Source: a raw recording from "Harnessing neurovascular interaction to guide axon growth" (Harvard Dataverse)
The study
The authors grow microvessels from human brain endothelial cells (hCMEC/D3, unlabelled) and GFP-labelled human brain vascular pericytes in a collagen/hyaluronan hydrogel inside a microfluidic device. No neurons or axons are described in this assay.

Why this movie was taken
It is one of many barrier-assay recordings, made at several stage positions per device, with or without 10 U/mL thrombin. The file name indicates static culture (read as grown without flow) and names no thrombin; day 5 is taken from the paper. 4-kDa FITC-dextran is perfused through the gel, outside the vessels; pump rate and perfusion onset are unrecorded. Single panel, one confocal plane, no projection. Grey is 488 nm fluorescence, in which GFP (bright cells) and dextran (diffuse) share one channel; dye-excluding cells or lumens look dark. 59 frames, 61.1 s apart, 0 to 59.0 min (time 0 is frame 1); 0.82 µm/pixel. Smoothed and downsized, with one fixed contrast and gamma 0.7. Not registered: gel or focus drift can shift cells or take them out of the plane. Abrupt view changes and horizontal seams are artefacts. Not every field need contain a lumen, and the recording may be uneventful.

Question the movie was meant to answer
How does fluorescence outside and inside any vessel lumens in this plane compare over time during dextran perfusion?

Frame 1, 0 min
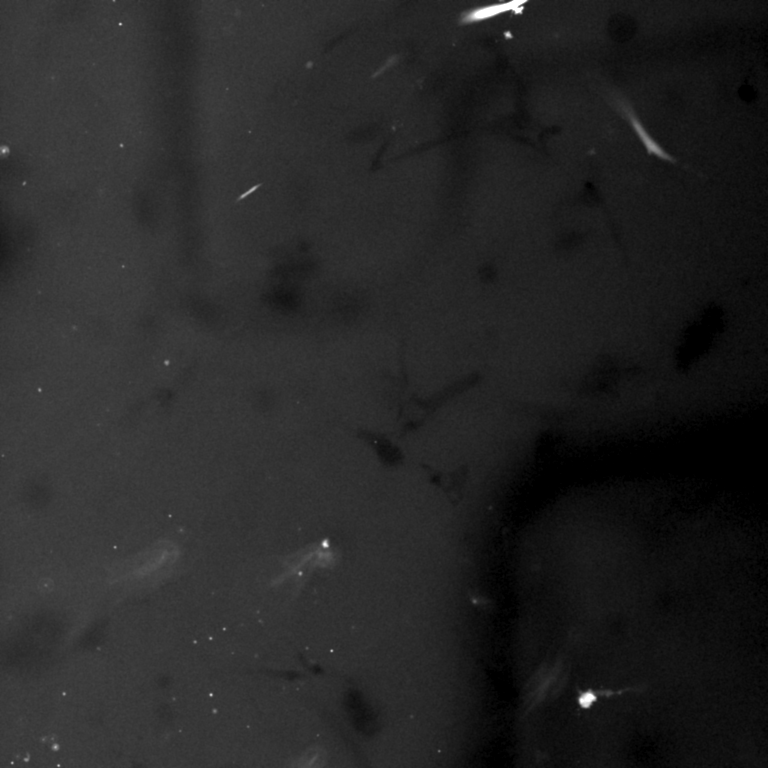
Brain endothelial cells and pericytes share a collagen/hyaluronan gel here. In brain capillaries, endothelial cells enclose a lumen and seal their borders with tight junctions, while pericytes on the outer wall help stabilise that barrier. The assay runs from outside in: 4-kDa dextran, small enough to diffuse readily through open gel, should stay out of a tightly sealed lumen and enter a leaky one.

Dextran appears to have already reached much of the gel, though unevenly: the matrix is brightest on one side and dims across the field, probably because the tracer is still spreading, although uneven illumination could contribute. A wide, bent band, roughly 50 µm or more across, remains nearly free of signal. It may be a dye-excluding lumen, but its soft edges also fit an out-of-focus structure or device feature. The gel in its bend is dim too, so dextran may be arriving there late.

Spindle-shaped GFP pericytes extend thin processes, and one rounded, very bright cell with a single process may be stressed. Small dark bodies, some branched, are probably unlabelled endothelial cells excluding dye; none shows a clear lumen. One frame cannot separate a true barrier from incomplete tracer delivery.

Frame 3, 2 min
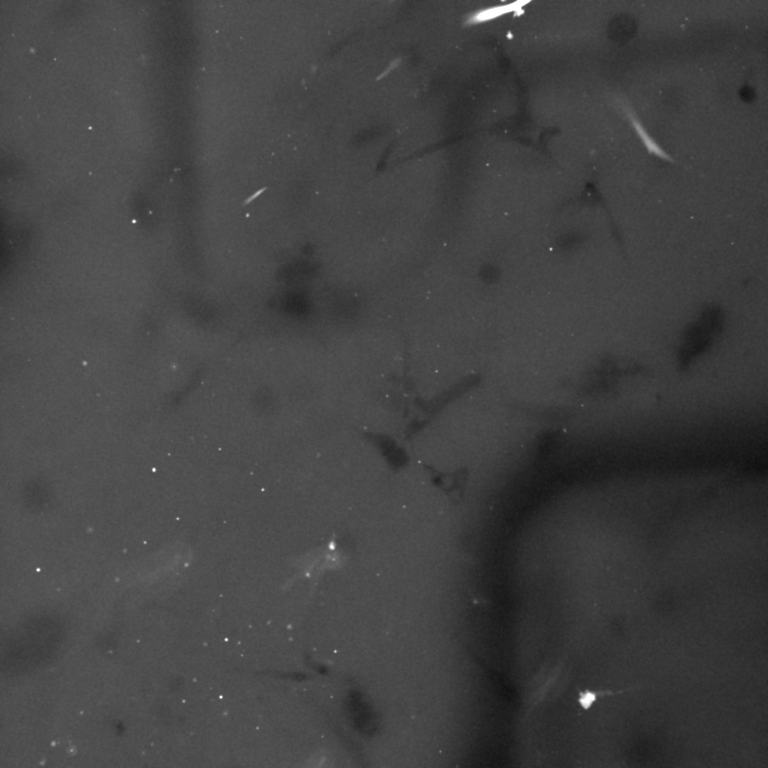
Dextran is still filling the gel: fluorescence rises steadily through both minutes, and the initially dim side and the pocket inside the bend catch up, so the gradient flattens. The unlabelled cells keep excluding tracer and now stand out more sharply, while the fainter pericytes fade into the background, probably because dextran is rising around them rather than because they are losing GFP.

Cells on the dextran-rich side shift together by several micrometres toward the dimmer side, while those across the field hardly move. That is too coordinated for migration, so perfusion pressure is probably straining the gel. Pressure-driven flow would also help explain filling faster than I would expect from diffusion alone across this field.

The bent band brightens with its surroundings but stays darker. Leakage into a lumen could do this, but fainter bands with similar rounded corners now show elsewhere, making defocused device structures more likely. No clear lumen is available yet to test the barrier.

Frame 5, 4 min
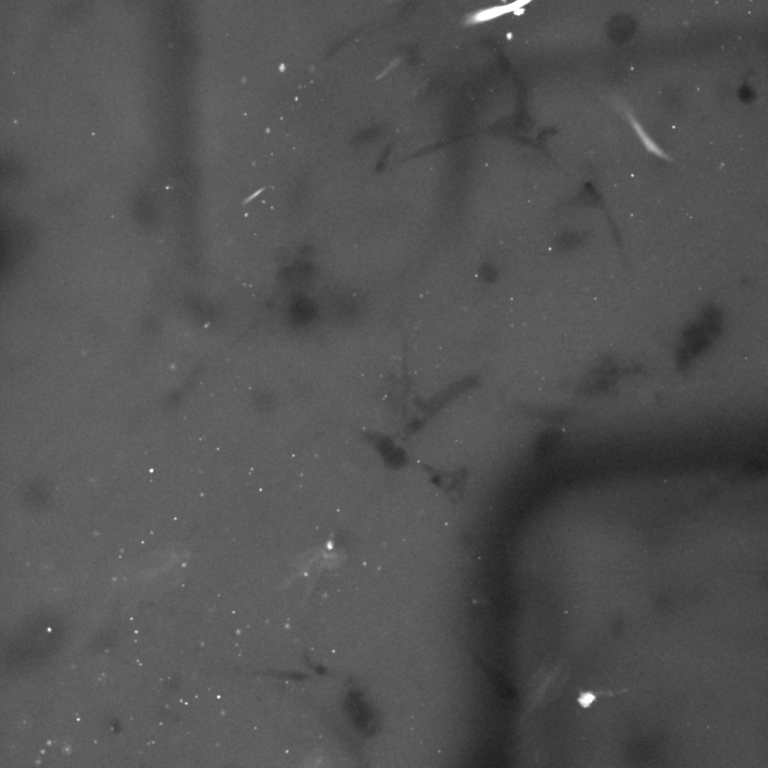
Dextran keeps loading the gel, and the side that started dim, including the pocket inside the bend, gains most in proportion as tracer spreads into it. The gradient flattens further but has not gone, so delivery is still incomplete.

The small unlabelled cells remain dark while the gel around them brightens, so most tracer is still outside them. Several, probably endothelial, show branches and thin processes more clearly, which dye filling in around them or a slight focus change explains better than new outgrowth. The faint pericytes are harder to pick out above the rising background.

The gel reaches its greatest displacement at about 3 min, when cells on the dextran-rich side lie roughly 7–10 µm from where they began, and then reverses. By 4 min they have sprung back together by about 3–4 µm, while cells across the field move 1 µm or less. Such an uneven recoil fits elastic gel relaxing as the driving pressure eases, and argues against stage drift, which should carry all cells equally.

The bent band brightens alongside its surroundings but stays darker. Light from dextran above and below the plane could produce that rise, so it is not evidence of leakage, and no cell-lined lumen is identifiable.

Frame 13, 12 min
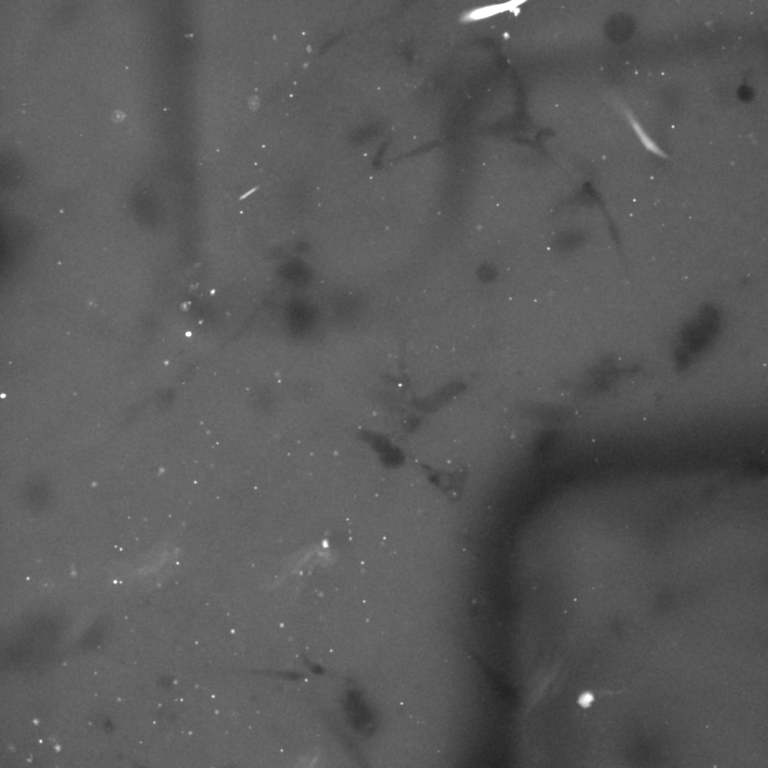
Dextran is still loading the gel, but far more slowly: filling drops abruptly at about 4 min and then continues at a slow, steady pace, adding roughly 14% by 12 min. The pocket inside the bend stays dimmer, so delivery is not yet uniform, and nothing shows a plateau so far. The unlabelled cells remain dark, showing no obvious tracer uptake, and with no identifiable lumen the barrier is still untested. The bent band also stays darkest, brightening only in step with the gel.

Cells on the dextran-rich side keep slipping back together and by about 7 min lie within roughly 2 µm of where they began; after that they hold still. Because the recoil and the fall in filling rate come together, the driving pressure probably dropped at about 4 min and the gel relaxed elastically. Some endothelial processes fade as neighbouring cell bodies become smoother, probably a slight focal shift rather than retraction.

Small bright particles change position from frame to frame, and a few lodge near one dark cell by about 8–9 min and stay. They are probably tracer aggregates or debris moving through fluid-filled spaces, some then trapped in matrix.

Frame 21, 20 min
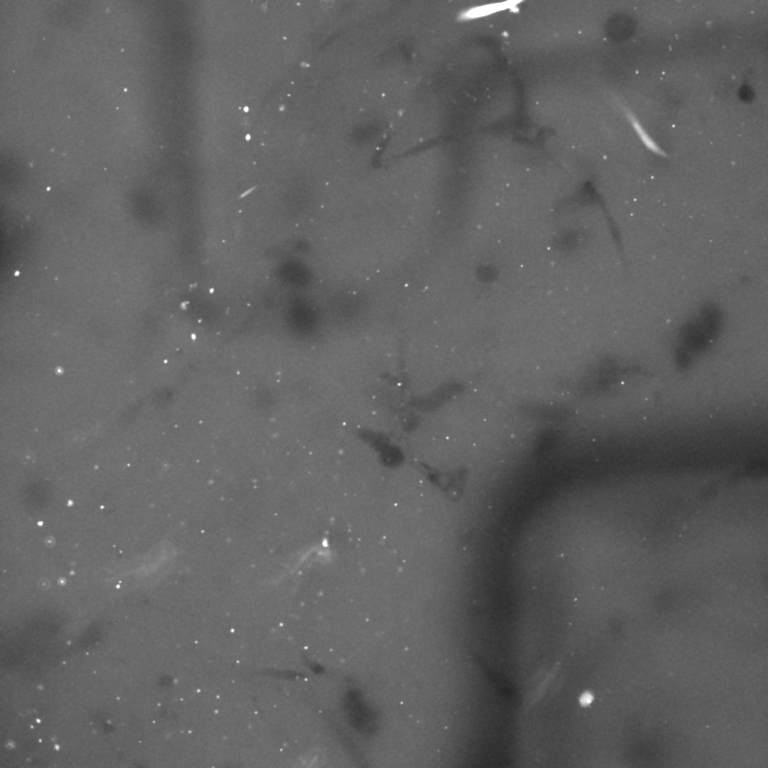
Dextran is still entering the gel at the same slow, steady pace: fluorescence gains about another 12% over these eight minutes, with no clear levelling off. The pocket inside the bend remains dimmer but gains proportionally more, so the gap is slowly narrowing. Late arrival therefore still explains part of that difference, although uneven illumination or light blocked by structures out of the plane may contribute.

The unlabelled, probably endothelial, cells stay dark and keep their positions. They are therefore still excluding most tracer, with no sign of membranes becoming permeable, but this tests individual cells rather than junctions. With no cell-lined lumen identifiable, barrier function remains untested.

The gel is almost still, with residual shifts of only about 1–2 µm, so its earlier recoil is over. One pericyte process sharpens while the thin process of the rounded GFP cell fades, more likely a small focal change than growth or retraction.

Some bright particles hold their places, probably trapped in matrix, while others appear or vanish between frames, especially on the initially dextran-rich side, suggesting that fluid there still carries them.

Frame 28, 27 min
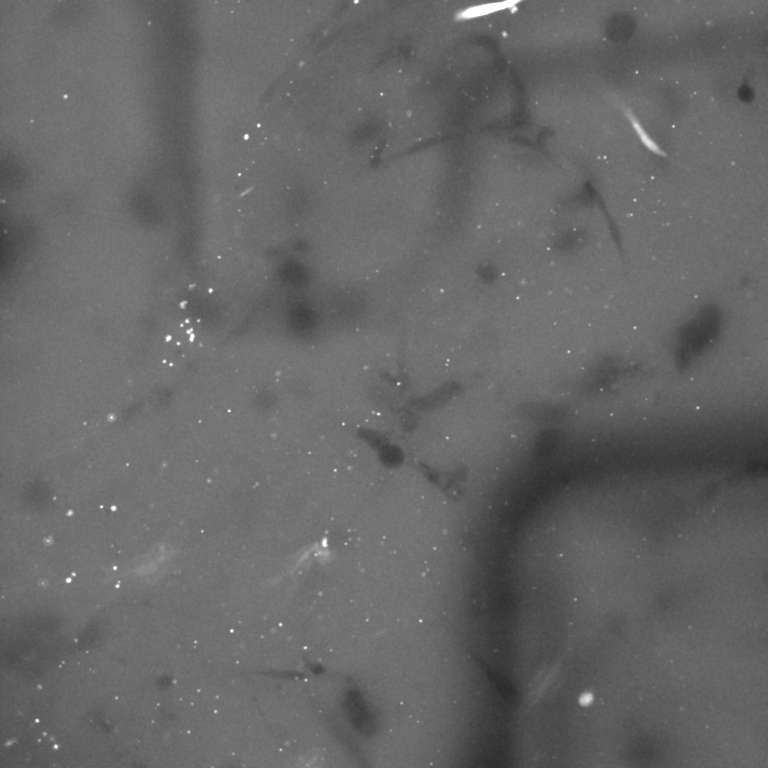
Dextran loading continues slowly: gel fluorescence rises about 7% over these seven minutes, and the pocket inside the bend, still dimmer, gains about 9–10%. The pocket is still catching up, so late delivery remains part of its dimness beside any optical cause. The unlabelled cells remain dark and in place, so they still exclude most tracer. With no cell-lined lumen identifiable, there is still no inside to compare with outside.

The clearest change is trapping of bright particles beside the faint dark cell where a few had already lodged. Several arrive together between about 21 and 22 min; most then hold position while a few more join, making a cluster of roughly a dozen. Particles farther toward the dextran-rich edge often come and go between minutes, so fluid there probably still moves. The cluster may mark where open fluid meets matrix that filters aggregates out; adhesion to the cell is another possibility.

Some endothelial processes sharpen while a small GFP-bright process dims, without displacement, so slight refocusing is likelier than remodelling.

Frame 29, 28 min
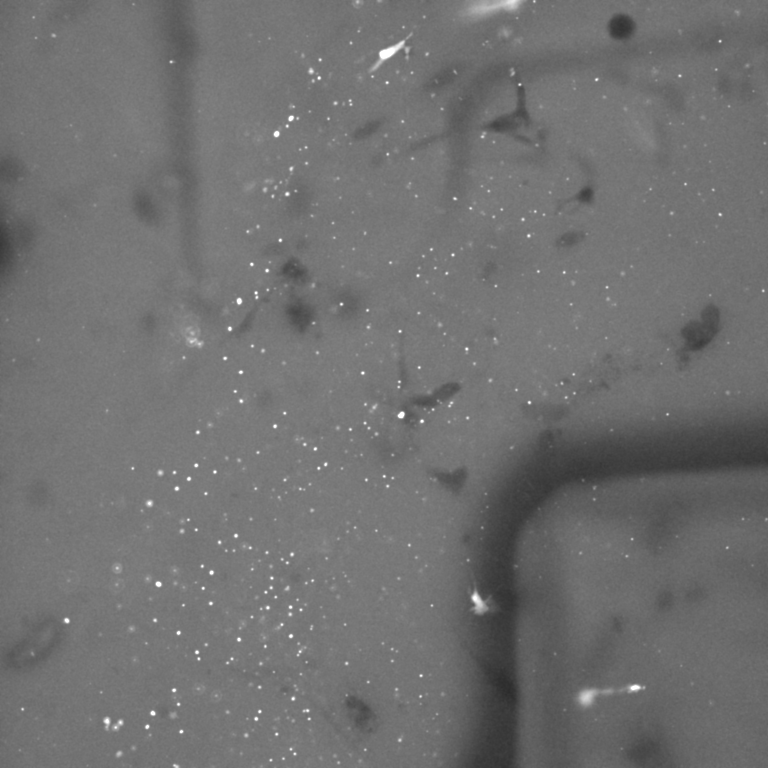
The gel has not remodelled here: in one minute the confocal plane has jumped to another depth, so different cells are being sampled. Several pericytes and dark, probably endothelial, cells vanish while others appear fully formed, including GFP-bright cells beside the bent band, far too fast for migration or death. The rounded GFP cell stays in place but now shows a long process, and the trapped particle cluster blurs where it was.

The gel reads about a tenth brighter at this depth, a step that comes with the change of plane and should not be read as a burst of dextran delivery. The newly visible unlabelled cells also exclude tracer. Particles are much denser here, nearly twice as many as a minute earlier and in a broad swath, probably because aggregates collect at this level rather than because a burst has just arrived.

The bent band and its fainter counterpart sharpen together with matching rounded corners, and the band narrows from about 60 to 30–40 µm. Its earlier width was therefore partly defocus, strengthening the case for device structures. Near the dextran-rich edge, a dark oval outline encloses gel-like brightness. It could be a small dye-filled lumen or a defocused cell; with no earlier view at this depth, it cannot show leakage.

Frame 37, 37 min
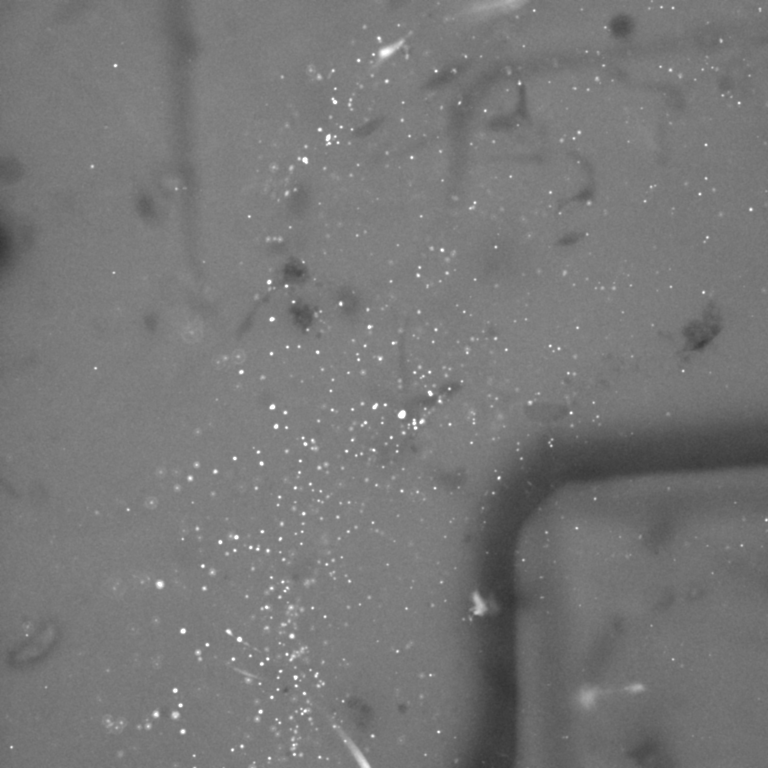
The confocal plane is creeping through the gel, more slowly than in the jump at 28 min, and this explains most of the apparent cell change. From about 32 min a GFP-bright process, probably from a pericyte, enters at the field margin and sharpens, while two other GFP cells blur and dim. Several unlabelled cell bodies fade to thin processes in place, so the plane is probably leaving them; retraction or dye entry need not be involved.

Particles become denser toward the bent band. Many stay fixed from minute to minute while the earlier cluster defocuses into rings, so the plane may be cutting a sloping, particle-coated gel surface. Continued deposition could add to this, and some of the earlier "arrivals" may also have been focus drift. By about 35–37 min the tip of a dark, straight object has slid into view at the dextran-rich margin.

Dextran is still rising, by about 7% in the gel and about 11% in the pocket inside the bend. The oval's outline becomes crisper, and its interior goes from slightly darker than the gel to about level or slightly brighter. That could be dye entering a small space, but it happens while focus is changing and without a clear endothelial wall, so it cannot test the barrier.

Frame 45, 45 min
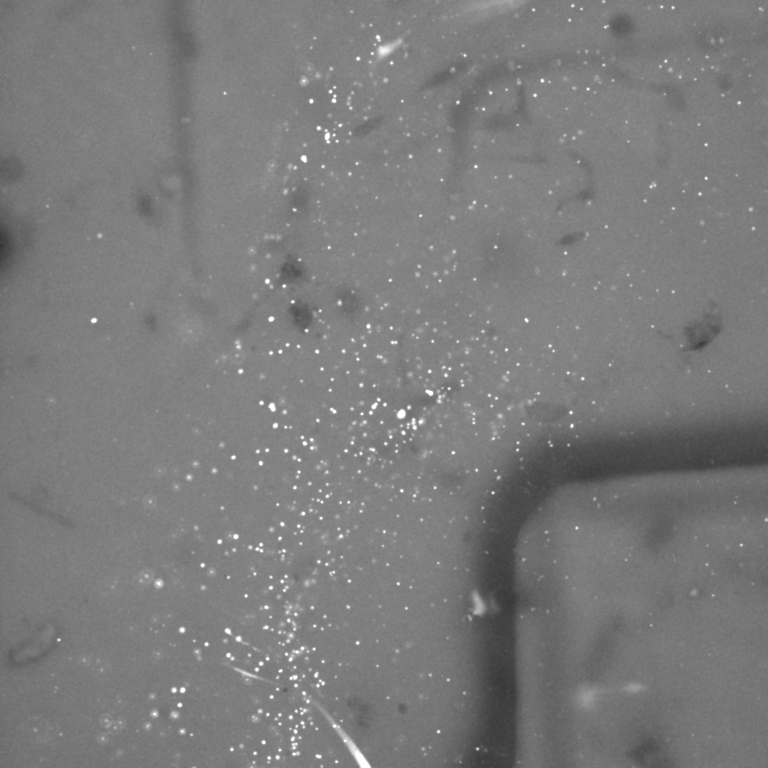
Bright particles are probably still being deposited on or in the gel. Most existing ones hold their places and many stay sharp, including the large one beside a dark process, while new sharp particles settle among them, raising the number in focus by about a fifth. That favours real accumulation more than my last note did, though slow focal drift is still adding or removing some. Isolated particles toward the dextran-rich side do not persist, so fluid there probably still carries them.

That fluid also seems to carry something larger. A dark, straight rod slides in from the dextran-rich margin, its leading tip advancing at about 6 µm/min on average and speeding up, until the whole rod is in view by 45 min. Nearby cells stay put, so this is transport of a loose object, probably a fibre or cell fragment, rather than a cell process growing or coming into focus.

Focal drift better explains the cell changes. The GFP-bright pericyte process at the field margin sharpens and appears longer, and a segment nearby brightens, possibly part of the same sloping process entering the plane. Meanwhile another GFP cell blurs and a branched unlabelled cell fades.

Dextran is levelling off, rising about 5%, and unlabelled cell bodies remain dark. The oval keeps a distinct outline around an interior about as bright as the gel or slightly brighter, so it remains no test of the barrier.

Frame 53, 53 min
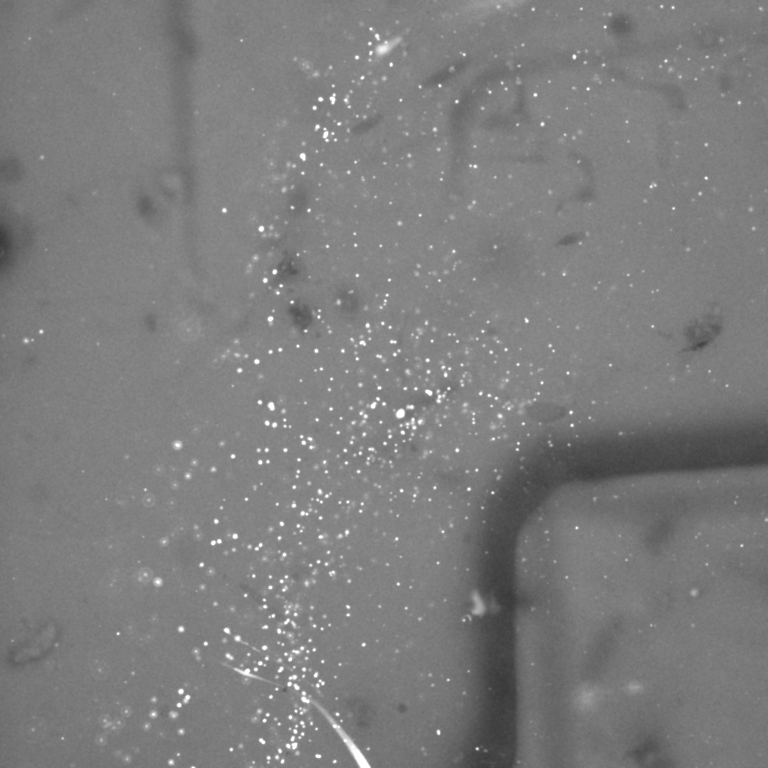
Fluid is still flowing on the dextran-rich side, and it now carries the dark, straight rod, about 60 µm long, across the field. The rod drifts toward the particle swath with little change in shape, turning slightly and quickening from about 10 to about 20 µm/min, and is almost lost at the swath's edge by 53 min. That is far faster than cell migration, and a dense gel should not let it pass, so it is probably a fibre or detached cell fragment in open fluid.

Nearby cells and existing particles stay put. A large particle appears by 48 min and stays, and others join beside the dark cells, supporting continued capture where moving fluid meets gel.

Dextran is now close to a plateau, rising only about 1%, and the unlabelled cell bodies still exclude it. The oval holds its position and its interior stays gel-like or slightly brighter, so barrier function remains untested.

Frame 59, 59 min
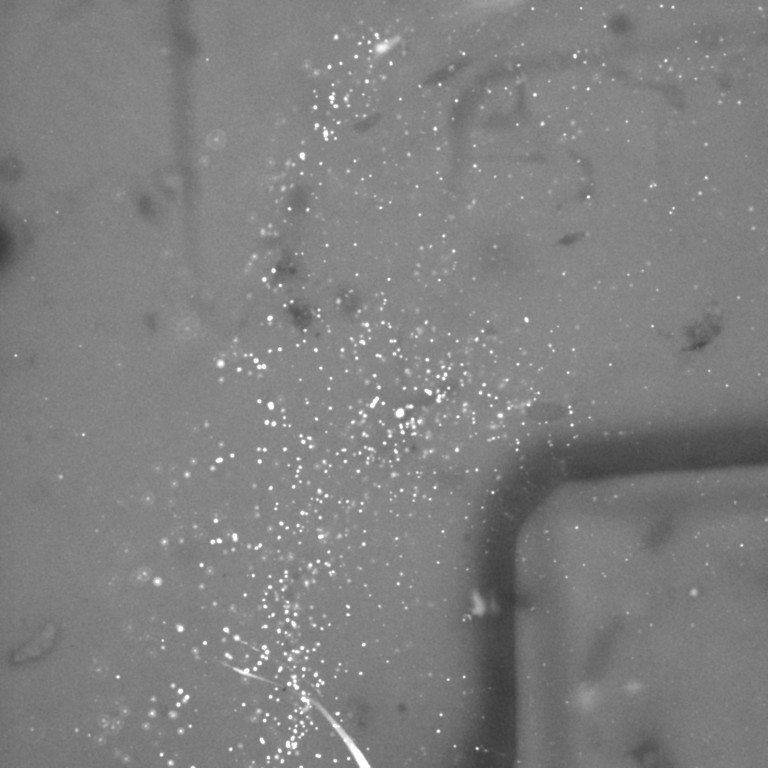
Moving fluid is still delivering particles to the gel, and capture can now be followed for a single one. A bright particle drifts toward the swath at roughly 10 µm/min, sharpens as it approaches, then stops beside another by about 57 min and stays. Another large particle appears at the swath's edge around 57 min and also holds, while those farther out keep coming and going. This steady drift followed by arrest supports trapping at the fluid–gel boundary over focal drift alone. The dark rod is no longer identifiable, so its fate is unknown.

Pericytes and unlabelled cells hold position, and dextran stays near its plateau outside the dark cell bodies. The oval's interior remains a few per cent brighter than the gel, with no real change over these minutes; passive leakage would normally only equalise the two, so weak cell fluorescence or defocus is likelier. After an hour, this field shows tracer loading but no identifiable lumen, so barrier function remains untested.

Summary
Brain endothelial cells and GFP-labelled pericytes share a porous gel, where tight junctions between endothelial cells should keep dextran out of any sealed lumen. Dextran had already entered unevenly by 0 min. It rose fast for about 4 min, then abruptly slowed to a steady climb that continued through 27 min. At the new depth it kept rising and came close to a plateau only from about 45–48 min. Early on, one side of the gel shifted by up to about 10 µm, peaking at 3 min, and sprang back almost completely by about 7 min, probably strained and relaxing under changing perfusion pressure.

Unlabelled, probably endothelial, cells stayed darker than the gel, so most dextran remained outside them. A focal jump at 28 min exposed different cells, and later drift explains most apparent gain or loss of processes, so I saw no convincing migration or remodelling. Bright particles gathered from 8–9 min and, at the new depth, continued settling through 59 min, probably where moving fluid met gel. From about 35 to 53 min the fluid also carried in a dark rod about 60 µm long. The bent dark bands are probably device structures.

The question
This movie does not answer the inside-versus-outside comparison. It shows only the outside half: gel fluorescence nearly triples from 0 to 4 min, gains about another third from 4 to 27 min, then at the new depth about 12% from 28 to 45 min and about 3% from 45 to 59 min. The pocket inside the bend starts far dimmer and keeps catching up. No cell-lined lumen can be identified. The bent band brightens but stays darker than the gel, which reflects neither leakage nor a barrier if it is a device structure. The oval, seen from 28 min, goes from slightly darker than the gel to slightly brighter by about 37 min and changes little after, but focus was shifting and no endothelial wall is clear. Darkness of single cells reports membrane exclusion, not junction tightness. The shared GFP–dextran channel and the focal jump further limit comparison.

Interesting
1. Particles arrest and accumulate in a swath (28–59 min). The gel edge may filter aggregates, or cells and matrix may bind them. I am fairly confident of capture, since one particle drifted and stopped by about 57 min, but not of the cause. Perfusing inert beads of several sizes through gels with and without cells, with z-stacks, would separate these.

2. Cells on one side of the gel shift together, then return (0–7 min), and dextran filling slows abruptly as the recoil begins. A drop in driving pressure on a poroelastic gel would explain both, and the deformation could strain cells. I am moderately confident, because distant cells barely moved and two other fields of the same static set shift and recoil at the same times. Embedded beads and stepped pressure, with later staining for stretch responses, would test it.

3. Unlabelled cells appear as isolated bodies or short branches without a visible lumen, while the oval's interior is a few per cent brighter than the gel from about 37 min. Vessel assembly may be poor here, and the oval may be a damaged, dye-binding cell. Confidence is low from one shifting plane; z-stacks with CD31, ZO-1 and a viability dye, compared with flow culture, would help.

